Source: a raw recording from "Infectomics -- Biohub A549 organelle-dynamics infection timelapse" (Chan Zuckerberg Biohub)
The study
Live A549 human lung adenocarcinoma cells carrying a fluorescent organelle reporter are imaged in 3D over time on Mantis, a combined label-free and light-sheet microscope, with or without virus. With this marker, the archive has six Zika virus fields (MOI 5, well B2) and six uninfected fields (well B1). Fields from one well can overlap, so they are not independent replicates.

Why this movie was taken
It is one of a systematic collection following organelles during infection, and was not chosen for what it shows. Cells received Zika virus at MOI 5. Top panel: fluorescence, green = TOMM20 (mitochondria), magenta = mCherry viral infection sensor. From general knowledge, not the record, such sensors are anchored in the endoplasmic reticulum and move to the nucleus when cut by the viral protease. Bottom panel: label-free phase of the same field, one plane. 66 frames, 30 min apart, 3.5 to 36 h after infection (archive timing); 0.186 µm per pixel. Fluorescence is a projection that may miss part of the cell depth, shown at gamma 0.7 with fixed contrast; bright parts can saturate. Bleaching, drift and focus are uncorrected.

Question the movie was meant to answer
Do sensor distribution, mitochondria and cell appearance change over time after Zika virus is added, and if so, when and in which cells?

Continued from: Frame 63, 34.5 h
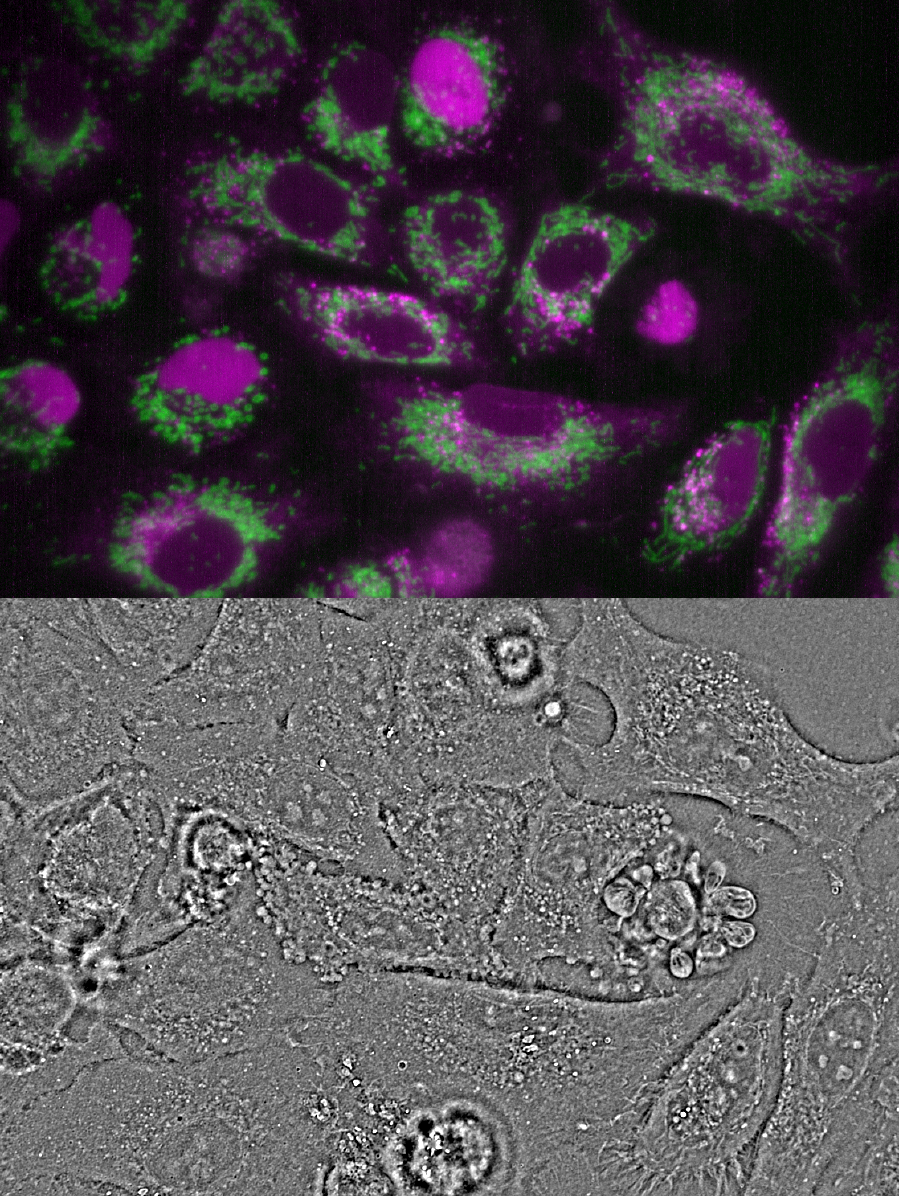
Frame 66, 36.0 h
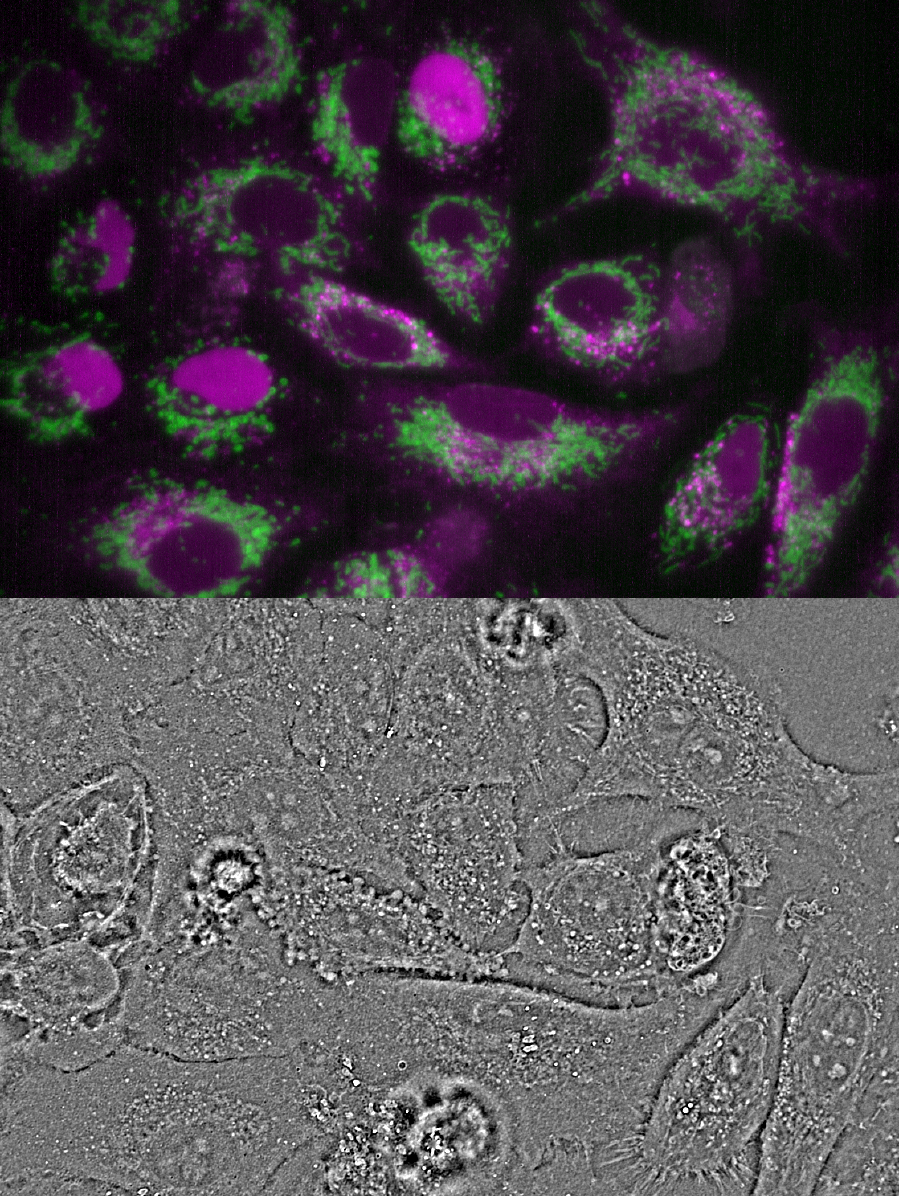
The dead oval-nucleus cell now loses its membrane barrier. Its large blebs break down by 35.0 h, while mCherry stays concentrated in the shrunken nucleus through 35.5 h. By 36.0 h only a dim, swollen, granular ghost remains, so the protein has probably leaked out in secondary necrosis after apoptosis, as suggested for the paired-nuclei cell.

Three moderately to strongly bright responders on the left survive. In two, a round, mitochondria-poor zone indents or displaces the nucleus. In other work Zika gathers ER into perinuclear replication compartments (PMC10754076), and in A549 cells its replication vesicles cluster on one side of the nucleus (PMC13288479), but a vacuole could look the same. The upper one, a daughter of the division at 24.5 h, contracts inside a sharp border and may be nearing death. The third, sister of the lobed-nucleus cell, has mitochondria in short dots and small rings, suggesting fragmentation.

The dim-nucleus cell beside the ghost shifts toward it, its mitochondria still tubular. By the end, selective sensor response, first convincing at 16.5 h, coexists with a dim, mostly intact majority. It precedes several deaths, but one strong responder still survives near the top.

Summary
These A549 cells keep an epithelial sheet working by migrating, dividing and reshaping their organelles, while a minority probably begin making viral protease. Zika RNA is translated at the ER, and such sensors generally release mCherry into the nucleus when the viral protease cuts them (PMC9640912). Until about 11 h, nuclei stay dim and TOMM20 shows mostly tubular mitochondria that move as cells contract and spread. The oval nucleus begins to rise at about 11 to 13 h; by 16.5 h it and the paired nuclei are selectively bright, and the compact cell near the gap is a less certain responder that later leaves the field. A nucleus near the top brightens more slowly, from about 14 h to the end, and several on the left follow after 20 h. Dim cells keep dividing to at least 32 h. By 28 h, two cells with moderate or dim nuclei collapse. The probably binucleate responder dies by 30 h, a left responder by about 33.5 h and the oval-nucleus cell by 34.5 h, whose remnant becomes a leaky ghost by 36 h, consistent with apoptosis followed by secondary necrosis. At 36 h most cells remain dim, with mitochondria still mostly tubular.

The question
Largely answered for the sensor, less so for mitochondria. Nuclear mCherry is low at 3.5 and 7.5 h, selectively raised by 16.5 h, and present in further cells near the top by 19.5 h and on the left by 28 to 36 h. The oval nucleus reaches more than three times its early level while its dim neighbour stays flat. In two uninfected fields no measured nucleus reached the range of the strong responders at any time, whereas after 20 h about a quarter of the nuclear measurements here did, so the rise goes with the virus, although only one well of each was compared. Mitochondria change later and less consistently: strong responders keep networks around their nuclei at 23.5 h, whereas by 34.5 h one left responder has dots and small rings, and dead cells lose TOMM20. Phase shows contraction, blebbing and ghosts from 25 h; the uninfected frames viewed showed rounding and division but no comparable series of blebbing deaths. No independent viral marker was used, so cleavage itself is inferred, and dim cells may still be infected. Only the paired nuclei reach the display's limit, from 28 h.

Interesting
1. Two left responders at 36 h have round, mitochondria-poor zones displacing or indenting their nuclei, and a similar zone opened between the paired nuclei hours before that cell died. These could be viral replication compartments, which in A549 cells cluster on one side of the nucleus (PMC13288479). Confidence is low to moderate, because vacuoles would look similar. Staining for double-stranded RNA, NS3 and ER, or correlative electron microscopy, would decide.

2. Sensor strength does not predict the order of death. The lobed-nucleus cell, only moderately bright, collapses by 28 h after a faulty division, before stronger responders, while a bright cell near the top survives to 36 h. Different innate responses could matter, since RIG-I signalling protects A549 cells from Zika-induced death (PMC7349056). The order is clear but the cause is not. Tracking many cells in both wells with caspase, interferon and DNA-damage reporters would test this.

3. Division and sensor response are not separate fates. The cells seen dividing are dim at the time, but at least two later responders on the left were born in divisions at 20.0 and 24.5 h, and brightened afterwards. Mother cells may already have been infected, or daughters may have been infected later; a slow cell cycle in strong responders also remains possible, as none was seen to divide. Confidence in the lineage is good, in the cause low. A FUCCI reporter with viral RNA counts per cell would separate these.

